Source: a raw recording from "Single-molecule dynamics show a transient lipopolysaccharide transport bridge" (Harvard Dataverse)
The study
The authors film single dye-labelled subunits (LptA, B, C, D or E) of the machine that carries LPS from the inner to the outer membrane, in bacteria inferred to be live Escherichia coli. Recordings follow spot movement or spot lifetime, with some proteins induced by arabinose or LpxC inhibited, each with controls.

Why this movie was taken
It is one of several recordings of labelled LptB, the cytoplasmic ATPase of the inner-membrane complex, in cells carrying an arabinose-inducible LptC-LptA fusion; here induced (concentration unknown), for comparison with uninduced cells. Grey is labelled LptB (inferred from strain numbers; dye unknown); cell outlines are not shown. TIRF lights only the cell side next to the coverslip. Frames are 0.10 s apart, 0 to 15.2 s, the start of a 41 s recording, with no stimulus during it. The field is a spot-rich 30.7 µm crop, 0.080 µm per pixel, smoothed and background-subtracted; the brightest objects saturate. There is no bleach or drift correction. Spots can vanish by bleaching, blinking or leaving the lit zone; some may be dye on the glass. Brightness and spot counts cannot be compared between movies.

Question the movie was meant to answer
How do individual LptB spots behave over time, moving or staying in place, when the LptC-LptA fusion is induced?

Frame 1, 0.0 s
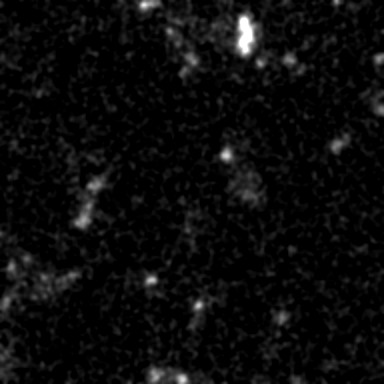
LptB is the cytoplasmic ATPase of the machine that carries LPS to the outer membrane. From other work, two LptB copies sit beneath the membrane proteins LptF and LptG, and ATP binding and hydrolysis drive LPS out of the inner membrane onto LptC. LPS then passes along a periplasmic LptA bridge to LptD and LptE in the outer membrane. LptB itself spans no membrane, so its motion reports on the complex holding it. A complex free in the inner membrane should wander, whereas one bridged to the slow-moving outer membrane should stay nearly fixed. Here the cells have been induced to make an LptC-LptA fusion, which could change how readily bridges form or how long they last, and the recording tests which behaviour LptB shows.

At the start, labelled LptB appears as sparse compact spots, plausibly single or few complexes. Several foci line up over about 4–5 µm, roughly the length of a rod-shaped cell, so they probably share one. Dimmer, diffuse patches may be LptB moving during the exposure, or signal from deeper in a cell. The saturated body, about 3 µm long, could be a heavily labelled or damaged cell. Isolated spots could be dye on the glass, and one frame cannot separate bridged from mobile LptB.

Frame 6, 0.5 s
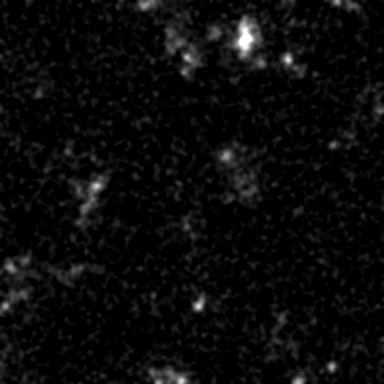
Over this half second, LptB shows two kinds of behaviour. Some molecules hold position: the isolated spot below centre, the upper focus of the two-focus cell, the spot beside the saturated body and two spots at the outer side of the lower-left haze, about 3 µm apart, each stay within about 0.1–0.2 µm. A membrane complex diffusing at a guessed 0.05 µm²/s, the value reported for clustered cytochrome bd in E. coli (PMC4276291), would typically move about 0.3 µm, so these suit LptB held in bridged complexes, though half a second is short and dye on glass would also stay put.

Other signal, in the rest of the haze and the patch near the central spot, rearranges from frame to frame without a traceable spot. This is probably LptB moving within an exposure, either in unbridged complexes or free in the cytoplasm.

One isolated spot fades by 0.2 s, and the two-focus cell's lower focus weakens by 0.4–0.5 s. Neither visibly travels away, so bleaching or blinking is as likely as a bridge releasing. The saturated body dims within 0.2 s and then levels off, which steady bleaching alone would not do.

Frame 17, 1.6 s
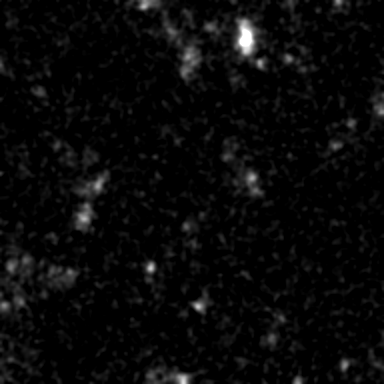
The held LptB population stays held for another second. The isolated spot below centre and the upper focus of the two-focus cell are still within about 0.1–0.2 µm of their earlier positions, whereas free diffusion at the earlier guessed rate would spread them about 0.5 µm. That strengthens the case for LptB in bridged complexes, though for the isolated spot dye on glass still fits.

The two-focus cell's lower signal persists, shifts and is brighter by 1.6 s, so its earlier weakening was not a lasting loss. Blinking or LptB moving through that end could explain it.

In the central patch, LptB appears in turn at three places 1.5–3 µm apart: the lower end at 0.6–0.7 s, the upper end at 0.8–1.1 s, and one side by 1.5–1.6 s. A membrane complex could hardly cover the nearly 3 µm between the first two in 0.1 s, so these are probably separate molecules lighting in turn.

In the lower-left haze, one focus holds within about 0.2 µm from 1.0 to 1.3 s. Another, about 4.5 µm away, brightens at 1.4 s and stays nearby, dimmer, to 1.6 s. Both look like short stationary visits. A compact spot about 6 µm from the second appears at 1.6 s, too far to link as one membrane-held LptB.

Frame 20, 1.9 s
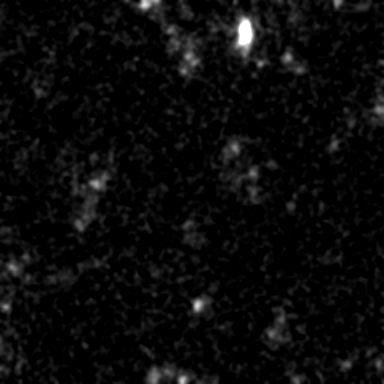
LptB now shows a short stationary visit. The spot that appeared at 1.6 s holds within about 0.2 µm through 1.7 s, dims by 1.8 s and is gone at 1.9 s. This could be LptB briefly captured in a bridged complex, but it vanishes without a visible departure, so bleaching, blinking or dye touching the glass fits equally well.

In the two-focus cell, the upper LptB focus still holds its place while the lower one fades between 1.8 and 1.9 s. The weak focus left near that pole lies about 1 µm from it, too far for a membrane complex in one frame. It matches a shoulder already present at 1.8 s, so it is probably a second molecule left behind.

At the side of the central patch, LptB's focus dims into a spread-out patch at 1.8 s and is back within about 0.4 µm at 1.9 s. That fits a held molecule that blinks better than a jump elsewhere. A second weak focus lights at 1.9 s near the upper end, about 1 µm from the one seen there before, so it is probably another molecule.

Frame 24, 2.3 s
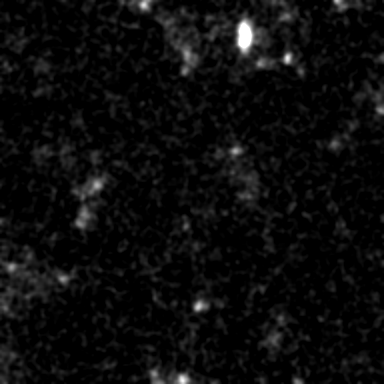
LptB in the lower-left haze keeps both held and changing molecules. The outer focus still holds within about 0.2 µm. A neighbour about 1.5 µm away brightens at 2.0 s, stays put, and is faint again by 2.3 s. Between and around them the signal keeps rearranging, so held and unbridged LptB probably coexist. At 2.3 s a compact focus appears within about 1 µm of a diffuse patch seen at 2.0–2.1 s. Mobile LptB could have been captured there, but one frame cannot exclude a blink.

The two-focus cell's pole LptB brightens at 2.0 s, then its signal stays within about 0.2 µm as a second signal persists roughly 0.8 µm inward. This supports two molecules or complexes there.

In the central patch, the new upper focus, about 1 µm from the one seen in the first second, now persists to 2.3 s within about 0.2–0.3 µm while the other end goes diffuse. Its persistence weakens the idea of LptB alternating between sites. The isolated spot remains fixed, still compatible with dye on glass.

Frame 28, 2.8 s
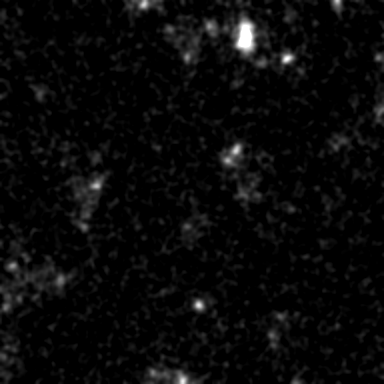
LptB in the central cell shows how held and mobile molecules can share one cell. The upper focus stays within about 0.2 µm throughout, as expected if its complex is bridged to the outer membrane. Beside it, diffuse LptB signal at 2.6–2.7 s becomes a second compact focus about 1.2 µm away by 2.8 s. A mobile molecule may have slowed or been captured there, but a blink-on would look similar and one frame cannot show how long it stays. The cell's other end remains mostly diffuse.

The LptB spot beside the saturated body dims and broadens at 2.4–2.6 s, then brightens at the same site. Blinking of a held molecule fits better than release and rebinding, so fading alone should not be read as bridge loss.

At the lower-left haze's inner edge, LptB remains traceable within about 0.3 µm despite flickering. That makes a single-frame blink unlikely, but slow diffusion could account for its shift.

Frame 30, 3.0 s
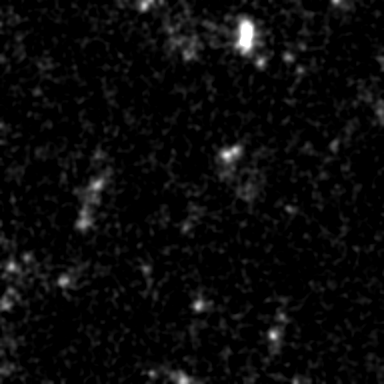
LptB in the central patch now separates into two behaviours. The upper focus stays within about 0.1–0.2 µm, as expected for a complex bridged to the outer membrane. Its new neighbour remains visible, so it was not a one-frame blink, but it shifts about 0.2 µm by 2.9 s and then about 0.5 µm by 3.0 s. That weakens my earlier suggestion of capture there. If it is one molecule, the second step exceeds the slow rate assumed so far and suggests faster, unbridged LptB, which could still be in the membrane: a small membrane protein in E. coli diffuses at about 0.4 µm²/s (PMC4276291), or roughly 0.4 µm per frame. It ends where a focus stood in the first second, so a different molecule lighting at an old site could also explain it.

The spot beside the saturated body dims in place while another site, about 2.2 µm away, is brighter. LptB did not transfer between them, because the second site has been lit since the start.

In the lower-right pair, one focus brightens and holds within about 0.2 µm. At the lower-left haze's inner edge, LptB also stays close while surrounding signal thins, consistent with a held molecule among mobile ones.

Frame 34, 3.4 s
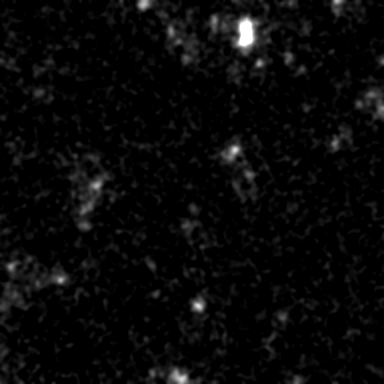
LptB in the lower-right pair gives the clearest loss so far. Its bright focus stays within about 0.2 µm while dimming through 3.1 and 3.2 s, becomes a diffuse patch at 3.3 s, and has no compact focus by 3.4 s. A complex leaving its bridge and wandering could do this, but bleaching or blinking beside other mobile LptB fits equally well.

In the two-focus cell, the upper LptB focus holds within about 0.1 µm. The lower signal spreads, and its strongest part lies roughly 0.8 µm inward by 3.3 s. By 3.4 s it has separated into an inward streak and a weak pole focus, suggesting mobile LptB passing near a more persistent molecule.

The central cell's two LptB foci remain about 0.8 µm apart when resolved, trading brightness. The neighbour's persistence weakens my earlier suggestion that it was fast and unbridged. At the lower-left haze's inner edge, LptB ranges over about 0.4–0.5 µm, more than the isolated spot, so slow diffusion remains plausible there.

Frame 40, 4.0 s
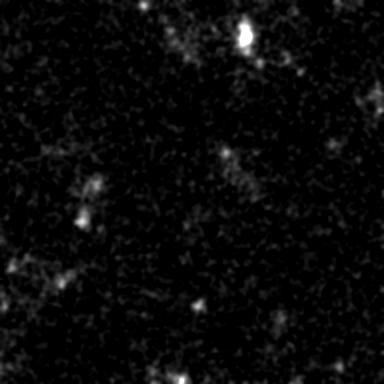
LptB at the lower-left haze's inner edge disappears and returns, so a lost spot here need not mean a broken bridge. Its focus is gone at 3.5–3.6 s, while another shows about 1.2 µm away. At 3.7 s signal returns to the original site as a broad patch, then tightens and holds within about 0.2 µm to 4.0 s. A membrane complex could hardly cover 1.2 µm in 0.1 s, so two molecules blinking, or mobile LptB caught at that site, fit better. The return weakens my slow-diffusion reading.

In the two-focus cell, the upper LptB stays held. The pole focus flickers within about 0.4 µm and brightens at 4.0 s as the signal linking them thins. Mobile LptB may have joined it, but dye recovery would look alike.

The central cell's brightest focus shifts about 0.7 µm through a two-lobed stage at 3.9 s, matching its earlier alternating sites rather than one travelling complex.

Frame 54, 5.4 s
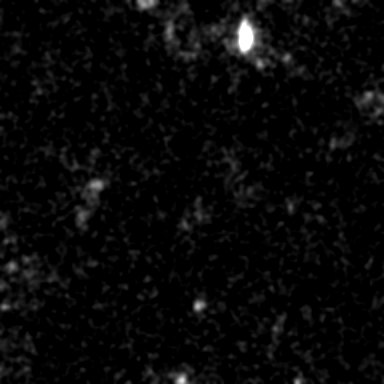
LptB at the lower-left haze's inner edge behaves like a held complex that then disappears. Broad and dim at 4.1 s, its focus is compact by 4.3 s, stays within about 0.2–0.3 µm through 5.2 s, is among its brightest in that last frame and is gone at 5.3 s. No spot visibly departs, so bleaching or blinking explains the abrupt loss as well as bridge release would, and this site has gone dark and recovered before.

In the two-focus cell, the upper LptB remains within about 0.2 µm throughout, whereas the earlier guessed diffusion rate predicts about 0.5 µm. This fits the bridged reading, but the focus has not had one dark frame since the start and is about as still as the isolated spot, so dye on the glass beneath the cell is not excluded. The pole signal stays near its site but weakens after 4.9 s; with no lasting brightening elsewhere in the cell, dye loss is likelier than relocation.

The central patch loses its compact upper focus between 4.4 and 4.5 s. Diffuse LptB signal persists, then thins by 5.4 s, so release into a mobile pool is possible but not shown; bleaching could leave an already mobile pool visible.

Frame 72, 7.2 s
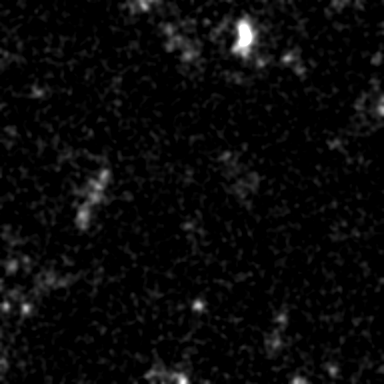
LptB in the two-focus cell spreads from two lit sites to several along most of its length. The upper focus keeps its place throughout, mostly within about 0.2 µm, so whatever holds it shows no break. At 7.1 s a compact focus lights about 2.5 µm below it and a fainter one about 1 µm beyond it toward the upper end. By 7.2 s these three, with weaker signal in the gaps, span about 4 µm. Several LptB molecules must contribute, either newly arrived at separate sites or recovering from a dark state, and mobile LptB may fill the gaps.

The pole signal brightens at 5.7 s, shifts roughly 0.5 µm inward and fades by 6.3 s. This corrects my dye-loss reading: either the earlier dimming was reversible or another LptB arrived. The 7.1 s focus lies within about 0.2 µm of where it faded, so one site is used again.

The central patch shows two stationary visits. A focus at its lower end lasts from 5.6 to 5.9 s within about 0.4 µm, and another about 3 µm away stays within about 0.3 µm from 6.3 to 7.1 s, as captured or bridged LptB would. In the lower-left haze, the outer LptB stays within about 0.2 µm for the whole interval.

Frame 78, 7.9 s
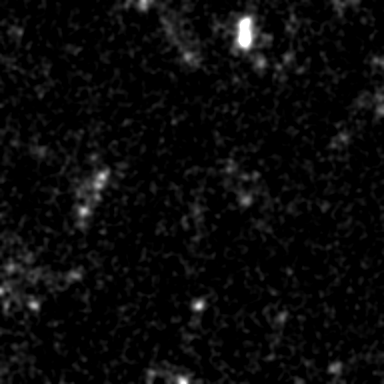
LptB in the two-focus cell sharpens from the 7.2 s chain into separate held sites. From 7.3 s the outermost focus, near the upper end, stays within about 0.2 µm, with the long-lived upper focus roughly 0.8 µm inward. The outer one fades at 7.8 s and returns at 7.9 s, so this loss was probably a blink rather than a broken bridge. About 3 µm away, the lower focus, already compact at 7.1 s, broadens and dims at 7.3 s, returns at 7.4 s and then holds within about 0.2 µm. Its return to the same site favours dye recovery over a fresh capture, though another LptB binding there is possible.

In the lower-left haze, one focus holds within about 0.2 µm while another, dimming and broadening at 7.4–7.5 s, ends about 0.6 µm from where it began. It jumps most in the last step, so slow wandering or a second LptB lighting nearby both fit.

The central patch's diffuse LptB gains a focus at its lower end by 7.7 s that remains to 7.9 s, perhaps brief capture.

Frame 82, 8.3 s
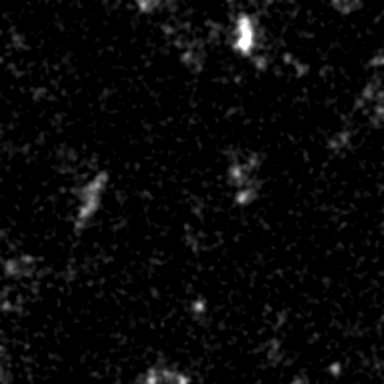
LptB in the two-focus cell now shows held and unheld molecules together. The lower focus broadens at 8.0 s and is back at 8.1 s, and the focus near the upper end keeps its place; both sites stay within about 0.2 µm. By 8.3 s both are still present at their sites, only slightly dimmer, but the gap between them has filled, with a third peak between, to give a near-continuous band about 5 µm long. Mobile LptB moving beneath held complexes, or a further molecule lighting up, is therefore likelier than bridge release.

The central patch's lower LptB focus dims at 8.1 s but reappears within about 0.3 µm, which favours a blinking held molecule over the brief capture I suggested. Its upper focus lies about 1.3 µm away from one frame to the next, too far for one membrane complex.

At the lower-left haze's inner edge, LptB shifts roughly 0.5 µm per frame after 8.0 s, then disappears: a mobile molecule, or successive blinks.

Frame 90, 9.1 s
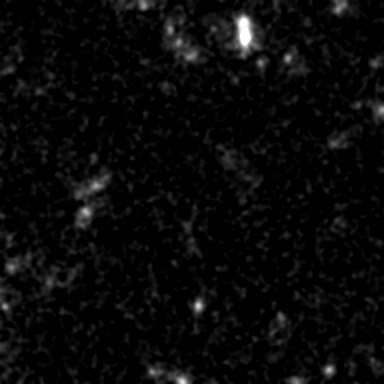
LptB in the central patch is lost from two separate sites, one after the other, rather than swapping between them. Until then both foci behave like LptB held in bridged complexes: the upper stays within about 0.3 µm to 8.8 s and the lower, roughly 2 µm away, within about 0.2 µm to 8.7 s. The lower is gone at 8.8 s. The upper drops sharply at 8.9 s and leaves only faint signal by 9.1 s. Neither visibly departs, so bleaching or blinking of two molecules is likelier than coordinated bridge release.

In the two-focus cell, the 8.3 s band again breaks into foci. The lower lies within about 0.2 µm of the same site at 8.8 and 9.1 s, supporting held LptB with mobile neighbours.

Beside the saturated body, LptB forms a row of foci about 2.5 µm long by 9.1 s. Its two end foci have been fixed there since the start, and a third lights between them, so this is an added molecule or dye recovery rather than a new chain.

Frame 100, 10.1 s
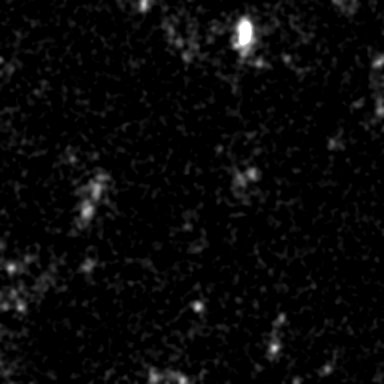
LptB in the two-focus cell again uses the same two sites, about 2.3 µm apart, with other LptB appearing between them. Both foci hold within about 0.2 µm from 9.1 to 9.3 s. The lower then gives way to diffuse signal and is bright again by 10.0 s within about 0.2–0.3 µm of its old place. The upper dims at 9.6 s and returns to its site at 9.7 s. From 9.7 s a third focus lies about 0.9 µm inward of it, and by 10.1 s the two blend into a short streak. Blinking of held LptB, or another LptB binding the same spots, fits better than lasting bridge release.

The central patch's pool was not exhausted, as the losses by 9.1 s might have suggested. Two foci about 3 µm apart are present by 9.8 s; one fades, while the other stays within about 0.2 µm to 10.1 s.

In the lower-left haze, one LptB holds within about 0.2 µm for the whole second, as a bridged complex should. At the inner edge, a newer focus wanders up to about 0.5 µm, leaving slow diffusion possible.

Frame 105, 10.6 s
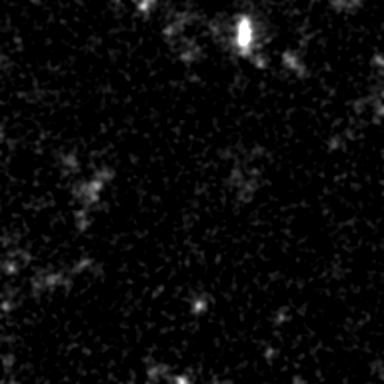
LptB in the two-focus cell dims at its lower site without clearly leaving it. The lower focus stays within about 0.2–0.3 µm at 10.1–10.2 s and weakens at 10.3 s as a thin band links it to the upper foci. At 10.5–10.6 s a weak peak remains within about 0.3 µm of the site, with another about 1 µm nearer the lower end. Dye loss from one of several molecules, blinking and release all fit. The upper signal stays within about 0.2 µm from 10.3 s, though blurred, suggesting held LptB with mobile neighbours.

The central patch's held focus dims at 10.3 s, is absent at 10.4 s and shows weakly again within about 0.3 µm at 10.5 s, more like a blink than a broken bridge. In the lower-right pair, the bright lower focus seen at 10.1–10.2 s weakens at 10.3 s and is lost by 10.4 s, while the upper one flickers and is back within about 0.2 µm at 10.5–10.6 s.

In the lower-left haze, one LptB holds within about 0.2 µm throughout, as bridging predicts, while another about 3 µm away is lost at 10.4 s. At the inner edge, LptB shifts about 0.5 µm before its signal elongates, keeping slow diffusion plausible.

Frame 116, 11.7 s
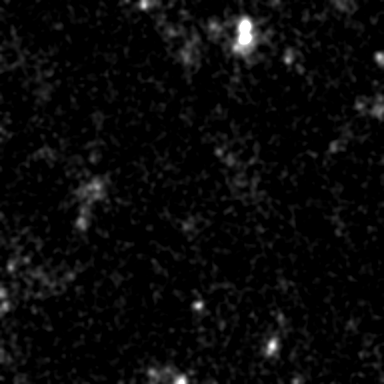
LptB in the two-focus cell shows again that a site can dim and be refilled. The upper signal stays within about 0.3 µm throughout. The lower-end focus is the brighter until 11.0 s, then at 11.1–11.5 s the brighter focus lies about 1 µm inward, where LptB had dimmed at 10.3 s. By 11.7 s the lower-end focus dominates again. Two held molecules blinking in turn explain this better than one complex shuttling. The straight chain at 11.3 s, about 2 µm long, includes the inward and upper foci with a third between them.

At the edge of the saturated body, an LptB spot lit since the start drops to background between 10.6 and 10.9 s and stays dark. It does not move first, so single-dye bleaching is the simplest reading, though release into an unseen state cannot be excluded. The central patch's held focus recovers at 10.9 s, then is lost after 11.2 s.

In the lower-right pair, compact LptB gives way to diffuse signal by 11.3 s. A focus condenses at 11.4–11.5 s and is bright at 11.7 s, within about 0.3 µm of its 11.0 s place, so dye recovery or rebinding at one site fits. In the lower-left haze, one LptB still holds within about 0.2 µm, and the inner-edge focus fades after 11.3 s.

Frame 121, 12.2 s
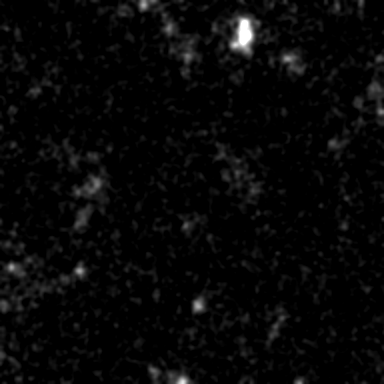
LptB in the two-focus cell keeps one held molecule beside a looser population. The upper focus stays within about 0.2–0.3 µm, as bridging predicts, although it broadens at 12.2 s. At the lower end, LptB's focus fades by 11.9 s as one appears roughly 0.9 µm inward, the same pair of sites as before. From 12.0 s both give way to a diffuse streak, probably mobile LptB exposed while the held dyes are dark.

In the lower-right pair, LptB holds within about 0.3–0.4 µm to 12.0 s, dimming and partly recovering, then loses its focus. By 12.2 s a faint streak about 2 µm long remains. This weakens any idea of lasting capture, but release cannot be told from bleaching beside already mobile LptB.

At the lower-left haze's inner edge, weak signal condenses into a focus at 12.1 s that shifts about 0.3 µm in the next frame, either recent capture or dye recovery. The haze's outer LptB stays within about 0.2 µm throughout.

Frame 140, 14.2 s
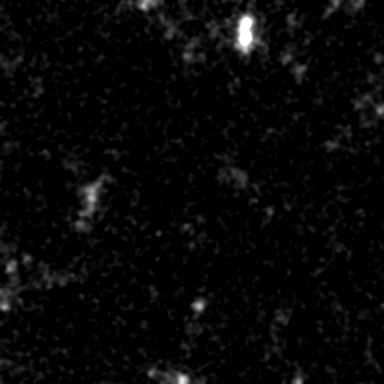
LptB in this interval divides into long-held molecules and cells where the mobile signal dominates. The lower-left haze's outer LptB stays within about 0.2 µm throughout, dimming at 13.3 and 13.9 s without going dark. It has been lit at this place in every frame since the start, over which the earlier guessed diffusion rate predicts about 1.7 µm of spread. It is therefore held, by a bridge or, since it has never blinked off, by dye stuck to the glass.

At the inner edge, the focus dims into a weak patch at 12.5 s but is bright again at 12.6–12.8 s within about 0.3–0.4 µm of its place, as a blinking held molecule would be. Fainter signal then lies up to about 1 µm away by 13.1 s and is lost by 13.2 s. A molecule released and moving off could do this, but a second LptB lighting nearby fits too.

In the two-focus cell, the upper LptB keeps its place to 13.9 s. By 14.2 s the strongest signal lies about 1 µm inward, near a secondary peak already present at 12.9 s, so dimming of one molecule and brightening of another is likelier than movement.

The central patch and lower-right pair show mainly diffuse LptB without a lasting focus.

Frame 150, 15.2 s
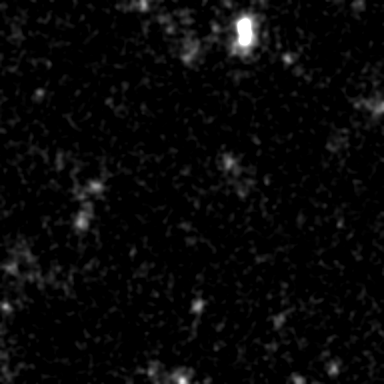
LptB in the two-focus cell gives a candidate for a moving molecule. The upper focus keeps its place when resolved. At 14.3 s a second, brighter focus lies about 1 µm inward of it; the strongest focus below it is about 2 µm away at 14.5 s, 2.3–2.5 µm by 15.0 s and 3.2 µm by 15.2 s. Unbridged LptB diffusing along the cell could do this. The focus is weak at 14.8 s, though, and both the starting and later sites have been lit before, so separate molecules lighting in turn remain possible.

LptB in the central patch is held at one end and then lights up at the other, with no sign that one complex travelled between them. A focus emerges at the lower end by 14.4 s, stays within about 0.3–0.4 µm to 14.9 s and is gone at 15.0 s. By 15.2 s the upper end has a focus about 2.7 µm away, at a site already faintly lit at 14.7 s. This fits separate molecules, each briefly captured or recovering from a dark state.

Beside the saturated body, LptB stays within about 0.2 µm throughout, as bridging predicts, while a partner about 1.4 µm away dims in place. At the haze's outer edge, a focus dims and returns to within 0.2 µm by 15.2 s, more like blinking than lasting bridge loss.

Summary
LptB is the cytoplasmic ATPase that powers LPS extraction. From other work, an LptB₂FG complex hands LPS via LptC (PMC6744409) to an LptA bridge reaching LptD and LptE. Since LptB spans no membrane, its motion reports on its partners: bridged complexes should stay nearly fixed, while unbridged or cytoplasmic LptB should wander.

Three behaviours appear. A few spots, including the two-focus cell's upper focus, the haze's outer spot and the spot beside the saturated body, are lit at one place in essentially every frame to 15.2 s. Within the cells, other foci stay put for a few tenths of a second to about 1.5 s, then vanish and often light again at the same site. Around them, diffuse signal rearranges between frames and in the two-focus cell fills a band at 8.3 s. Foci vanish without a traceable departure, so bleaching, blinking and bridge release cannot be separated; the spot at the saturated body's edge, lost for good at 10.7 s, looks most like bleaching. Signal outside that body falls by about a quarter, as bleaching would cause; no other trend is clear.

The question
Partly answered. With the fusion induced, many LptB spots stay within about 0.2–0.3 µm while other LptB forms a shifting signal. The best held foci inside cells are the inner haze edge at 4.3–5.2 s, the two-focus cell's lower inward site at 7.4–8.5 s and the central patch at 6.3–7.1 s. This persistence is more than chance: the two-focus cell's brightest changing focus typically moves 0.2 µm between frames, against about 1 µm if the frames are shuffled. The always-lit spots would have spread about 1.7 µm at the guessed rate, but they are about as still as the isolated spot and barely blink, so some may be dye on glass. Companion recordings show such spots with and without induction, and in one uninduced control three lie away from any cell. The best candidate for movement is in the two-focus cell at 14.3–15.2 s. The movie gives no reliable bridge lifetime or mobile fraction, and alone it cannot show what the fusion changes.

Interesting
First, LptB returns to the same sites after going dark: the inner haze edge at 3.7 s, and the two-focus cell's inward site in at least five spells between 5.8 and 11.4 s. Blinking is likeliest, but lasting outer-membrane docking sites could recapture complexes. I am fairly sure of the return and unsure of the cause. Labelling LptD alongside LptB and comparing dark times with dye on fixed cells would test it.

Second, neighbours differ: the two-focus cell mostly keeps foci, while the central patch is often diffuse. That patch is about 2 µm wide with two parallel ridges, so it is probably two touching cells, and foci on opposite sides need not share one. Uneven fusion expression, labelling or contact with the glass could cause the difference. Confidence is low; measuring fusion level, cell outline and LptB mobility together would help.

Third, the diffuse LptB need not be cytoplasmic. A small membrane protein in E. coli diffuses at about 0.4 µm²/s (PMC4276291), enough to blur over about 0.4 µm in one exposure, so unbridged membrane complexes could contribute if they move that fast. Confidence is low. Millisecond exposures, sparser labelling and an LptB mutant unable to bind LptFG would distinguish these.

